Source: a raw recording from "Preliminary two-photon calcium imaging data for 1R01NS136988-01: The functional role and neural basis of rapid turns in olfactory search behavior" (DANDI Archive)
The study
In the fly's central complex, GLNO neurons relay self-motion information through the paired noduli to the compass (EPG) neurons, which track heading. The authors image GLNO neurons in tethered flying Drosophila during mechanical or visual stimulation simulating rotation at different speeds, to ask how mechanosensation contributes to estimating self-rotation during rapid flight turns (saccades).

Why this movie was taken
It is one of many recordings, from a visual yaw motion session; it was not chosen for what it shows and may be uneventful. Female, 3 days old (sub-26), UAS-GCaMP7f;UAS-tdTomato x Gal4-R76E11. Left panel: GCaMP7f (brighter with calcium). Right panel: tdTomato, an activity-independent reference, same field. The file's channel labels appear swapped, so the assignment is inferred. The two noduli lie one above the other; which is the fly's left is not stated, and the picture may be rotated or mirrored. The clip is a 59.67 s excerpt, 157 frames about 0.38 s apart, each averaging 6 raw frames (about 15.7 Hz), background-subtracted, smoothed, with a fixed contrast per panel. No motion or bleaching correction. Scale, stimulus times and wing movements are not given.

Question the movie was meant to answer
Does GLNO calcium signal in the two noduli change during a session of visual yaw motion in flight, and if so where and when?

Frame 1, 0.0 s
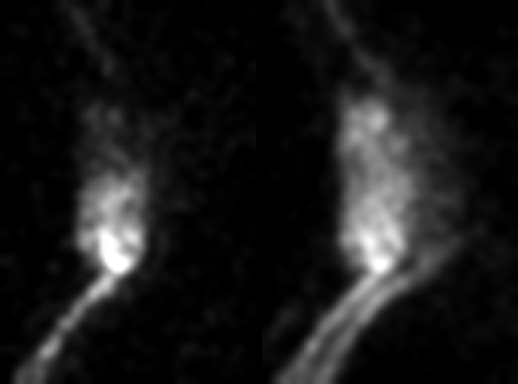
The GLNO neurons seen here carry information about body rotation from the lateral accessory lobe and gall into the paired noduli. In other work, their terminals contact PEN neurons, which shift the EPG activity bump around the compass as the fly turns [PMC9477501, PMC5440168]. A left-right difference between the noduli can therefore signal the direction of a turn, and its size could reflect speed. This session asks whether visual yaw motion alone, seen in tethered flight, changes that balance. GCaMP7f reports calcium in the terminals, and tdTomato shows where labelled neurites lie whatever their activity.

At the outset the two noduli are strongly unequal. GCaMP7f is high in the lower nodulus, most of all where its entering neurite meets the arbor, but only about a quarter as strong in the upper one. tdTomato fills both noduli, though somewhat more strongly at the base of the lower one, so the upper terminals are present and weakly active or at rest. Uneven labelling could explain part of the bright base but not the whole difference: measured against tdTomato, the lower side still holds about three times as much GCaMP7f signal. The neurite feeding the lower nodulus also carries GCaMP7f signal, while neighbouring tdTomato-labelled strands are much fainter in GCaMP7f.

This could be a response to ongoing yaw motion, or a resting or turn-related bias; without stimulus times or wing movements, one frame cannot decide.

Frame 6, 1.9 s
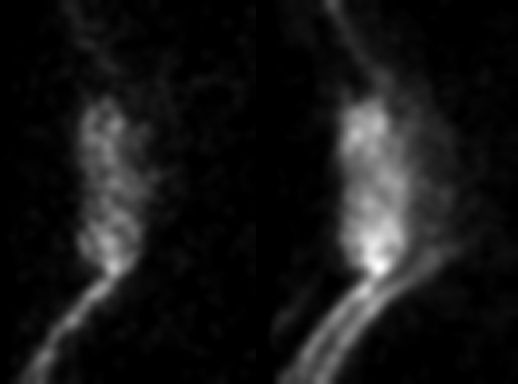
The balance between the noduli shifts: the lower GLNO terminals lose calcium while the upper ones gain it, leaving the two close to even by 1.9 s. The lower nodulus goes first. Its bright base dims over about 1.5 s, with the rest of the arbor following the same course. The upper terminals stay dim until a hint of a rise at 1.5 s, then nearly double in the next frame. tdTomato keeps nearly the same pattern in both, so opposite GCaMP7f changes are hard to explain by movement or focus.

The initial inequality was therefore not simply uneven labelling or a fixed bias. Drive to the lower side's GLNO neurons has probably waned, with calcium clearance and indicator decay stretching the fall, while the opposite side becomes active. That would fit a turn signal ending or starting to reverse, but whether visual motion or the fly's own steering causes it cannot be told here. The lower neurite still carries GCaMP7f signal, so that side is not silent.

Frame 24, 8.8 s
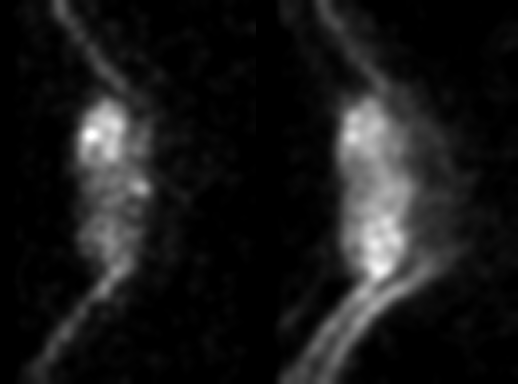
The GLNO balance has reversed: by 8.8 s the upper nodulus carries nearly twice the calcium signal of the lower one, a smaller difference than the roughly fourfold lower lead at the opening. The route there was not steady. The upper terminals first took a modest lead around 3.1-4.2 s, the sides evened near 4.6 s, and the lower terminals then led from about 5.7 to 6.9 s as the upper ones faded. From then on upper calcium climbed for about two seconds, while the lower terminals fell in steps, the sharpest at 8.0 s.

GCaMP7f also rises in the neurite running to the upper nodulus and weakens in the lower one, while tdTomato in both stays much the same. Each neurite thus follows its own nodulus, suggesting that whole GLNO neurons are being driven, not just their terminals locally modulated.

Opposite changes on the two sides fit a signed rotation signal, perhaps with excitation of one side paired with reduced drive to the other. The earlier alternation, upper then lower, could reflect short turns or changing visual motion; neither can be checked here.

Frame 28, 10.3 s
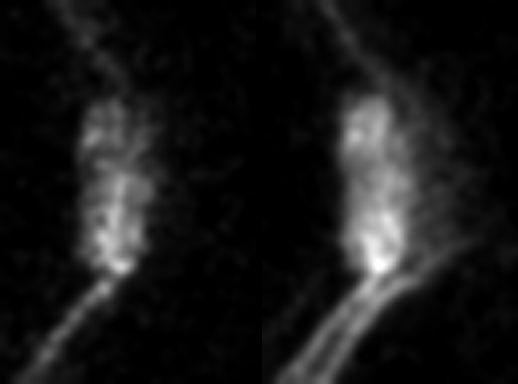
The GLNO balance flips back toward the lower nodulus, and most of the switch takes under a second. The upper side keeps its lead through 9.6 s while the lower terminals sink further, so the difference between sides was held for a while rather than being a brief peak. By 9.9 s the upper terminals are losing calcium and the lower ones are starting to recover. By 10.3 s the lower arbor and its base clearly lead, though less strongly than at the opening.

The neurites again follow their noduli, GCaMP7f strengthening in the lower and fading in the upper, which supports a change in drive to whole neurons. The upper neurite also dims slightly in tdTomato, so a small focus shift may exaggerate its loss, but cannot explain the lower side's gain.

The fall and rise overlap within about a frame, as expected if one turn-related input pushes the two sides in opposite directions. Probably the rotation signal reversed, but whether visual motion or steering reversed it remains unknown.

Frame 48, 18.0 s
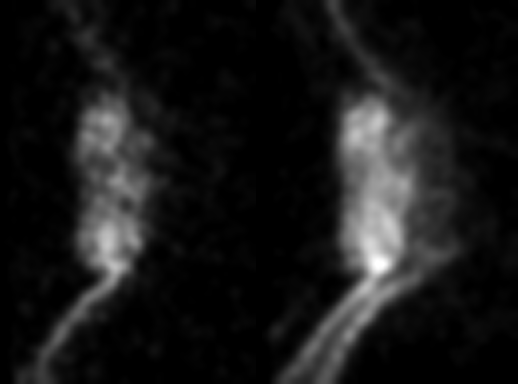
The GLNO balance swings repeatedly rather than settling. By 11.5 s the lower terminals have gained calcium and the upper ones are dim, but by 12.2-12.6 s the sides are even again. The lower side then jumps ahead at 13.0 s while the upper terminals stay moderately active, so both can be active together and the exchange is not a strict mirror image. From 14.5 to 16.1 s the lower side holds a lead about as strong as at the opening, the first such lead seen from start to end, which suggests input sustained for some two seconds. It is given up within about a second: the upper terminals lead modestly from 16.8 s, and by 18.0 s the two sides are nearly even.

GCaMP7f in the upper neurite fades when its nodulus is quietest and returns as it recovers, again pointing to changing drive to whole neurons. tdTomato keeps both arbors in view, so these are calcium changes rather than arbors leaving focus.

The varied size and length of these swings suggest a graded signal, probably related to turning. A repeating visual stimulus or the fly's own steering could produce it.

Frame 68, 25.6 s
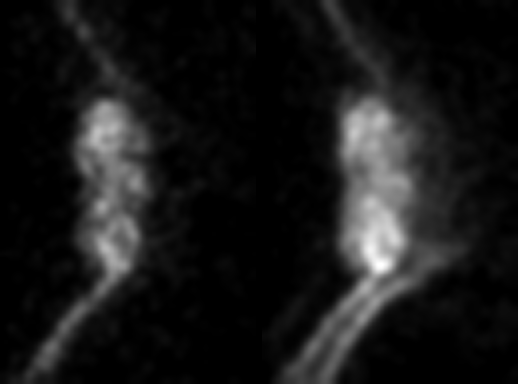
The GLNO balance makes another full swing, favouring the lower nodulus, then the upper, then the lower again, before returning near even with both sides moderately active. The lower terminals lead at 18.7-19.5 s. At 20.7 s the upper ones move ahead within a frame and hold clearly more calcium through 22.2 s. The sides draw level by 22.6-23.0 s, and the lower side then takes a strong lead, peaking at 24.1 s with the upper terminals at well under half its signal. Only the tail of that lead remains at 24.5 s.

GCaMP7f in the upper neurite is strong during its nodulus's lead and weak at 23.0 s, again favouring drive to whole neurons. The base and the rest of the lower arbor rise and fall together, so the brighter base probably reflects more labelled arbor there, where tdTomato is also densest, rather than a separately controlled compartment.

The upper lead suggests turn-related input lasting well over a second. The near-even state at 25.6 s probably reflects weak or balanced drive rather than silence; visual and steering causes remain inseparable.

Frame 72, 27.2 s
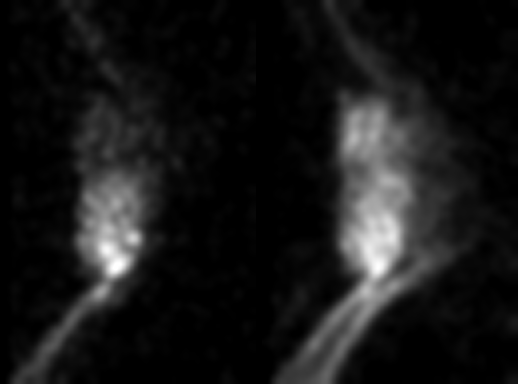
The GLNO neurons leave their balanced state for a strong lead by the lower nodulus, close to the opening inequality. At 26.0 s the upper terminals are still slightly ahead. The lower base and the arbor beyond it brighten together, starting at 26.4 s and nearly complete at 26.8 s, while the upper terminals fade a little later, reaching a low level only at 27.2 s. The slower loss is expected if calcium clearance and GCaMP7f decay outlast a drop in drive. The rise spans the lower arbor within the same frames, as whole-neuron excitation would; any spread from the entry outward is too fast to resolve here.

The upper terminals had moderate calcium to lose, which supports the earlier view that the even state was balanced activity rather than silence. Turn-related input probably both excites one side and withdraws drive from, or inhibits, the other. tdTomato still fills the upper nodulus, so the terminals have not left focus, although its neurite dims slightly in both channels. Whether visual motion or steering triggered the swing remains unknown.

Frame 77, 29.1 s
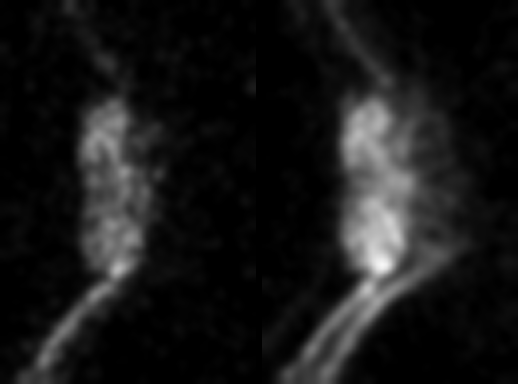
The GLNO neurons hold the lower-side lead for about two seconds in all, then give it up abruptly and return to near-even. The lower base stays high in calcium through 28.3 s while the upper terminals remain at about a quarter of the lower side's signal, so the turn-related input was probably sustained rather than a brief pulse. By 28.7 s the lower arbor has begun to dim and the upper terminals show a hint of recovery. Most of the change comes in the next frame: the lower arbor loses much of its GCaMP7f signal as the upper one rises clearly.

tdTomato stays similar in both noduli, so focus cannot explain these opposite changes. A fall this quick suggests drive to the lower side was cut sharply, perhaps with inhibition, since lingering input would stretch the decay. The lower neurite keeps a fair signal and the upper one recovers only weakly, so here the neurites follow their terminals less closely than before. Whether the visual motion changed or the fly altered its steering is still unknown.

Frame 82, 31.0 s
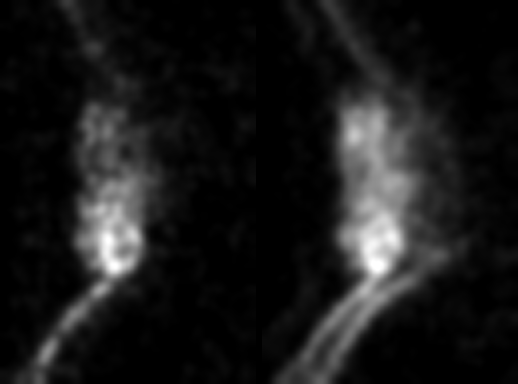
The GLNO balance tips briefly toward the upper nodulus, then swings back to a clear lead by the lower one. At 29.5 s the upper terminals move modestly ahead as the lower ones dim further, and they keep that lead at 29.8 s while the lower arbor starts to recover. Calcium then climbs quickly at the lower base by 30.2 s, when the upper terminals are still moderately active; these fade over the next two frames. As at 26-27 s, the gain precedes most of the loss, which fits quick excitation of one side and slower calcium clearance and GCaMP7f decay on the other.

The lower neurite dims by 29.5 s and brightens again as its terminals recover, so its fair signal at 29.1 s was probably a lag, not a break from whole-neuron drive. tdTomato rises a few percent at the lower base along with GCaMP7f, which probably reflects some GCaMP7f light reaching that channel; the calcium change is many times larger. The short upper lead probably reflects a weak or brief turn-related input, of unknown visual or steering origin.

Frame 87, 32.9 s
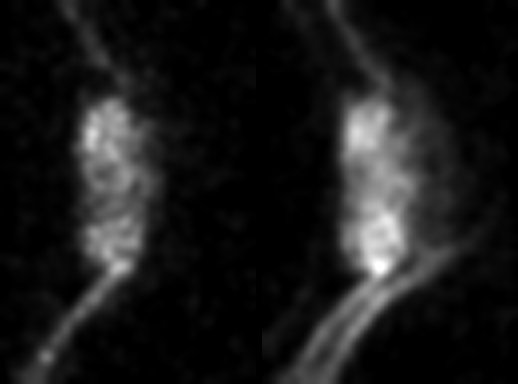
The GLNO balance moves back toward the upper nodulus, this time in steps. The lower terminals keep a clear lead through 31.7 s, so that side was favoured for about a second or more, which suggests sustained turn-related input. Most of their loss comes by 32.1 s, as the upper terminals gain calcium. The upper side then rises further and is slightly ahead by 32.9 s, while the lower arbor stays moderately active.

tdTomato remains strongest at the lower base, so the upper terminals' lead relative to labelled arbor is probably larger than GCaMP7f alone suggests. GCaMP7f also strengthens in the upper neurite by 32.9 s and weakens in the lower one, again fitting whole-neuron drive. The lower entry stays bright after the surrounding arbor dims, perhaps because labelled arbor is dense there or calcium lingers.

Drive probably shifted sides without silencing the lower neurons, as a weak or just-beginning reversal would do. Its visual or steering origin remains unknown.

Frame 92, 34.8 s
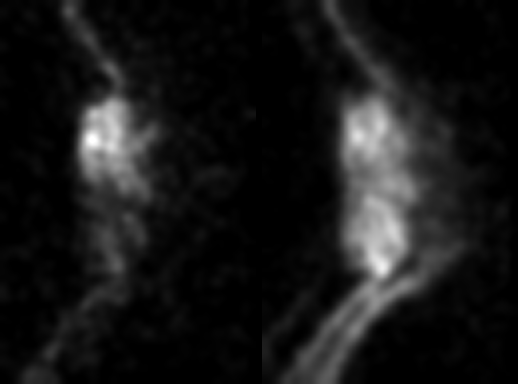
The GLNO balance completes its move to the upper nodulus and stays there, so the near-even state at 32.9 s was an early stage of a reversal rather than a weak one. The upper terminals gain the last of their calcium by 33.3 s, as the lower ones lose a third of theirs in the same frame; by 34.0 s the lower terminals are at their lowest so far, and the upper ones hold through 34.8 s. The lower side's loss is larger than the upper side's gain, so withdrawn drive or inhibition probably accounts for much of this contrast.

tdTomato still fills the lower nodulus, so its terminals are present but quiet. GCaMP7f in the lower neurite fades later than in its arbor, mostly by 34.8 s, perhaps because calcium clears more slowly there; the upper neurite is stronger by then.

This is the third held upper-side lead, after those beginning at 8.0 and 20.7 s, and the onsets are about 12.6 s apart. Such regular spacing is hard to expect from free steering, so a repeating visual stimulus probably sets the timing, directly or through the fly's turning response to it.

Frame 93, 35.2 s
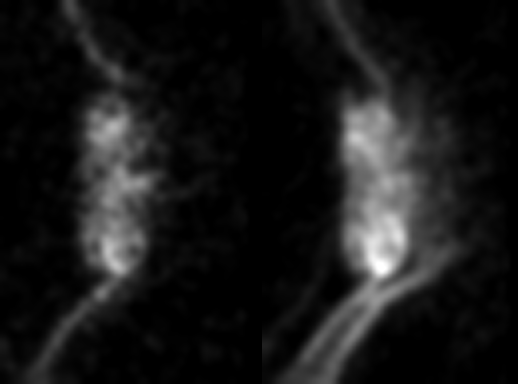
The GLNO neurons give up the sustained upper-side lead in a single frame, and the noduli come back to near-even. The upper terminals lose much of their calcium while the lower ones rise from their lowest level to moderate activity, strongest at the base. GCaMP7f also strengthens in the lower neurite where it enters the nodulus, so renewed drive to whole neurons is likely there. The upper neurite keeps much of its signal, perhaps because its calcium clears more slowly than in the arbor, as the lower neurite's did around 34 s.

tdTomato dims by about a tenth in the upper nodulus and strengthens slightly in the lower one, following GCaMP7f, probably because some GCaMP7f light reaches that channel; the calcium changes are several times larger. This roughly mirrors 29.1 s, when the lower side fell just as abruptly: drive to either side can apparently be cut quickly, perhaps with inhibition. The two earlier held upper leads also ended sharply, at 10.3 and 22.6 s, so this end comes on the same cycle of about 12.6 s. A repeating visual stimulus reversing or stopping is therefore a likelier trigger than a chance change in steering.

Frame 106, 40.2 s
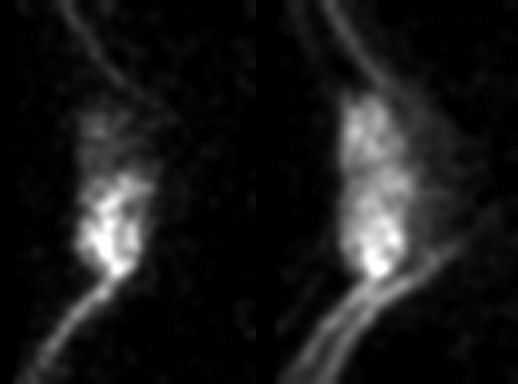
The GLNO neurons alternate weakly for over three seconds, then commit to a strong lower-side lead comparable to the opening one. From 35.6 to 37.5 s the lower side is mostly ahead in steps, clearly so at 36.3 s and most at 37.1 s, when its terminals hold about twice the upper signal. The sides are level again at 37.9 s and the upper terminals lead slightly by 38.6-39.0 s. The loss of the upper lead at 35.2 s was thus followed by a modest reversal, not just an end of turn-related input.

Most of the next switch takes one frame: by 39.4 s the upper terminals have lost nearly half their calcium and the lower ones have risen by a third. The lower terminals then build further, and by 40.2 s they are very bright almost throughout while the upper ones are dim. GCaMP7f strengthens in the lower neurite and thins in the upper, again fitting whole-neuron drive. tdTomato still fills both noduli, so loss of focus cannot explain the contrast.

The abrupt start suggests a sudden change of input, with excitation of one side continuing to grow and the other losing drive or being inhibited. Held lower leads began at about 14.5 and 26.8 s as well, again some 12.6 s apart, which favours a repeating visual stimulus as the timer.

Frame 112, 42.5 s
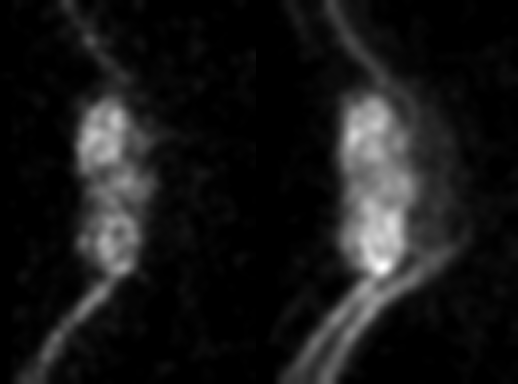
The GLNO neurons hold the strong lower-side lead to about 40.9 s, then release it gradually, and the upper nodulus ends modestly ahead. The lower terminals lose calcium in steps: the very bright base dims first, at 41.3 s, while the arbor farther from the entry holds until 41.7 s, and both then fall sharply at 42.5 s. The upper terminals begin recovering by 41.3-41.7 s, well before the lower ones finish falling, and make their largest gain in the final frame.

This decline takes over a second, unlike the abrupt loss at 29.1 s, so drive to the lower side was probably tapered at first rather than cut, with calcium clearance and GCaMP7f decay adding to the tail. The upper neurite is very faint while its terminals are quiet and partly regains GCaMP7f by 42.5 s, again fitting whole-neuron drive. tdTomato also rises slightly in the upper nodulus then, as it tends to when GCaMP7f does, so the step is mainly a calcium gain. The turn-related input probably waned and may be starting to reverse. Similar short upper leads appeared at 16.8-17.6 and 29.5-29.8 s, about one 12.6 s cycle apart, so the visual stimulus probably times this step too.

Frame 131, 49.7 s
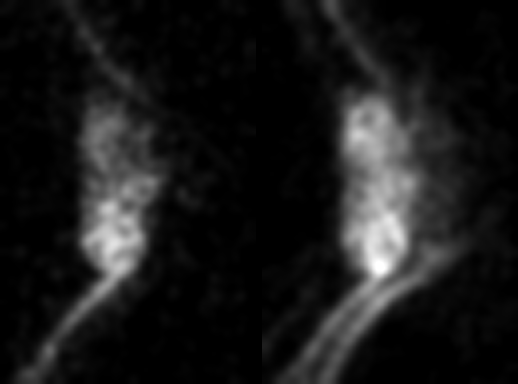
The GLNO balance builds a strong lead on the upper side, then reverses abruptly and favours the lower nodulus by 49.7 s. The upper side's edge at 42.5 s is interrupted by a brief lower lead at 43.2 s, and the sides are close to even at 43.6 s. The upper terminals then lead until 47.4 s. The contrast deepens in two steps: upper calcium rises at 45.9 s, and the lower terminals, moderately active until then, sink at 46.7 s to less than half their mean. Excitation of one side and lost drive or inhibition of the other therefore both contribute, slightly out of step.

Between 47.4 and 47.8 s the lead flips: upper calcium falls by about two fifths and lower calcium more than doubles. At 48.6 s both noduli are moderately active, with the upper briefly ahead again; the upper one then dims as the lower rises. GCaMP7f almost disappears from the lower neurite at 47.4 s and returns more slowly than its terminals, becoming strong only around 49-50 s. tdTomato remains clear in that neurite, so the loss reflects calcium and again supports whole-neuron drive.

The strongest upper contrast, from 45.9 to 47.4 s, comes one 12.6 s cycle after that of 33.3-34.8 s and ends as sharply, so a repeating visual stimulus probably reversed the input, directly or through steering.

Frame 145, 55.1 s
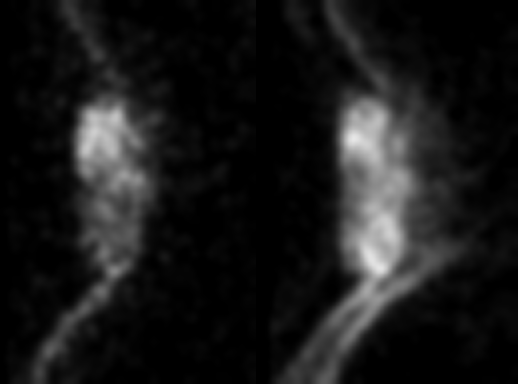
The GLNO neurons hold the lower-side lead from 49.0 to 54.3 s, the longest such run so far, then reverse to a clear upper lead by 55.1 s. Calcium at the lower base peaks at 50.5 s, eases at 50.9-51.6 s as the upper terminals partly recover, and strengthens again while the upper ones sink to about a quarter of the lower signal by 53.2 s. Turn-related input was therefore probably delivered in two bouts rather than one; because the drive itself is not known, the persistence says little about adaptation.

The reversal takes under a second after only slight changes at 54.3 s. GCaMP7f in the upper neurite, almost lost at 53.2 s, returns with its terminals, while the lower neurite dims but keeps some signal, probably because calcium lingers there. tdTomato shifts slightly the same way in both noduli, probably because some GCaMP7f light reaches that channel, and cannot account for changes this large. Excitation of the upper side thus probably contributes alongside lost drive below. The second bout and this reversal fall one 12.6 s cycle after those of 39.4-42.5 s, which favours timing by a repeating visual stimulus.

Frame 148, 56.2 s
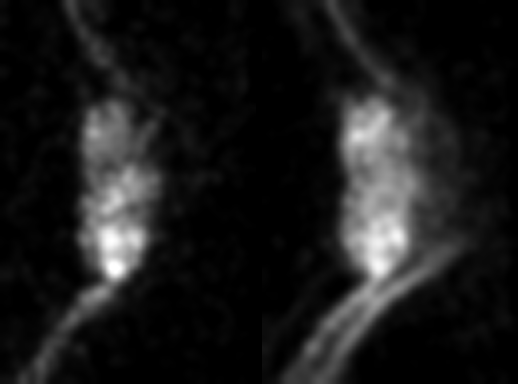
The GLNO balance returns to the lower nodulus after a short upper-side lead. That lead is still clear at 55.5 s, but the lower base gains calcium by 55.8 s as the upper terminals begin to dim. By 56.2 s the base is very bright and much of the lower arbor has followed, while the upper terminals stay moderately active. Renewed excitation of the lower side therefore probably drives most of this swing, with the upper side's loss less complete, perhaps because its calcium is still clearing.

The lower neurite thins in GCaMP7f at 55.5 s and strengthens near its entry by 56.2 s, fitting whole-neuron drive, but the upper neurite does not fade with its terminals and may lag. tdTomato rises by about a tenth in the lower nodulus while GCaMP7f doubles, so the gain is mostly calcium; some GCaMP7f light probably reaches the tdTomato channel. The upper lead lasted under about 1.5 s, suggesting brief turn-related input. Short upper leads followed by a lower one also came at 29.5-29.8 and 42.5-42.8 s, so this probably is the same step of a repeating visual stimulus.

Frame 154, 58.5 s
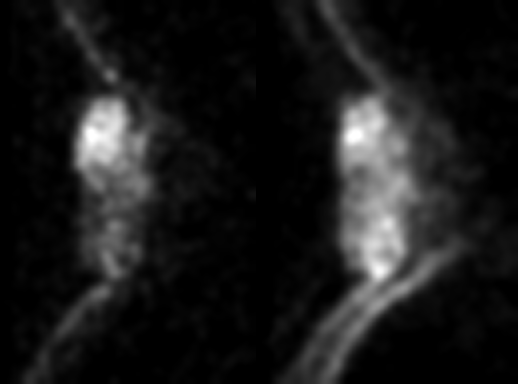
The GLNO neurons drop the lower-side lead within about a second, hover near balance, then swing to one of the clearest upper-side leads of the recording. The lower base loses its peak calcium by 56.6 s and the sides are close to even by 57.4 s, with the upper slightly ahead. The lower base recovers partly at 57.8 s, and the upper terminals move modestly ahead at 58.1 s. A large part of the swing comes in the final frame, as upper calcium jumps and the lower arbor sinks to a weak signal. Both excitation of the upper side and lost drive or inhibition below are therefore likely.

GCaMP7f sharpens in the upper neurite and fades in the lower, again fitting whole-neuron drive. tdTomato brightens slightly in the upper nodulus with GCaMP7f, probably because some GCaMP7f light reaches that channel, and the lower nodulus stays well labelled. Strong upper contrast set in at about 8.0, 20.7, 33.3 and 45.9 s, so this onset keeps the 12.6 s spacing to within about a frame. That regularity makes a repeating visual stimulus the likely timer, although the fly may be steering in response to it.

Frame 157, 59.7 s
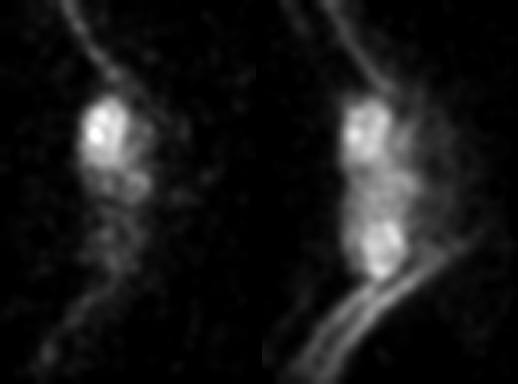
The GLNO neurons hold the upper-side lead to the end of the clip, so the jump at 58.5 s began at least a second of turn-related input rather than a brief pulse. The upper terminals stay high in calcium with no further gain, while the lower ones keep sinking to under half their mean signal by 59.3-59.7 s. After the initial excitation, the contrast therefore deepens mainly through calcium clearance and GCaMP7f decay below, probably with drive withdrawn or inhibited.

GCaMP7f in the lower neurite fades last, becoming thin and patchy by 59.7 s, as it did around 34 s, while the upper neurite stays clear. tdTomato remains strong in the lower nodulus and its neurite, so this loss reflects calcium.

Over this minute, GLNO calcium clearly changes, mostly in opposite directions in the two noduli, with many reversals taking one or two frames and leads lasting up to several seconds. From about 8 s the pattern repeats every 12.6 s, and it does so at matching recording times in other flies given visual yaw sessions. That fits a signed rotation signal timed by the visual stimulus. Without stimulus or wing records, a direct visual response cannot be separated from steering that the stimulus evokes.

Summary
GLNO neurons carry body-rotation information into the paired noduli. In other work they contact PEN neurons, which shift the compass bump [PMC9477501, PMC5440168]. Here their calcium moved back and forth between the noduli throughout the minute, the two sides changing oppositely (correlation about -0.9). The lower side led strongly at 0.0 s, the upper by 8.8 s and the lower again at 10.3 s. Held lower leads followed at 14.5-16.1, 26.8-28.7, 39.4-42.1 and 49.0-54.3 s, and held upper leads at 20.7-22.2, 33.3-34.8, 43.6-47.4 and 58.1 s to the end. Shorter, weaker swings lay between them, for example a lower lead at 24.1 s and another at 37.1 s. From about 8 s the sequence repeated every 12.6 s.

Many reversals took only one or two frames (0.4-0.8 s). Neurites brightened and faded with their own nodulus, so whole neurons were probably driven. tdTomato stayed in both noduli; it varied by only about 4-8% with GCaMP7f, against roughly 30-35% for GCaMP7f itself, probably through some GCaMP7f light reaching that channel, with small movements possible. Movement or focus therefore cannot explain the main swings. Excitation of one side, with withdrawn drive or inhibition of the other, is the likeliest mechanism.

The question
Yes, for whether, where and when: GLNO calcium changes in both noduli, mostly in opposite directions, throughout the clip. Comparing 0.0 s (lower high, upper about a quarter of it) with 59.7 s (the reverse) shows this best, since tdTomato fills both noduli at both times. The frames at 25.6 and 32.9 s show both sides active together, and 49.7 s shows a moderate lower lead.

For the cause, the movie gives good but indirect evidence that visual motion sets the timing. The 12.6 s cycle is far more regular than expected from irregular switching. Two of four other flies in visual yaw sessions show the same period, a third shares the timing on the recording clock, and the fourth matches only weakly; a fly given mechanosensory stimulation does not show it. What remains open is whether GLNO neurons respond to the visual motion itself or to steering that it evokes. The first several seconds fit the cycle poorly, so self-generated turning or a different stimulus phase may act there. Without stimulus times, wing movements or fly-side identity, neither turn direction nor speed tuning can be assigned.

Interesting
1. Each 12.6 s cycle holds several leads for either side, differing in strength and length. They could be yaw in both directions at different speeds. The cycle is well supported, its meaning a guess. Aligning the calcium to the stimulus log and wing record, and repeating with a still scene, would test it.

2. The noduli are not a strict see-saw: both can hold moderate calcium, and one side's loss can exceed the other's gain (34.0 s). This could mean tonic activity plus separate excitation and inhibition. The pattern is fairly certain, the mechanism a guess. Voltage imaging, or silencing candidate inhibitory inputs, would test it.

3. Neurite calcium lags its own arbor by about 0.2 s on both sides, most plainly when the arbor falls quiet (lower side, 34.0-34.8 and 59.3-59.7 s). Slower clearance in the neurite, or faster regulation at terminals, could explain this. Confidence in the lag is moderate, because it is shorter than one frame. Faster imaging would test it.

4. The tdTomato-labelled strand beside the lower neurite stays faint in GCaMP7f even when that nodulus is active. It may belong to another cell type in the driver line, or to neurons quiet in this session. The contrast is clear but the identity uncertain, and weak GCaMP7f expression is possible. Single-cell labelling, a split-Gal4 line and direct stimulation would distinguish these.

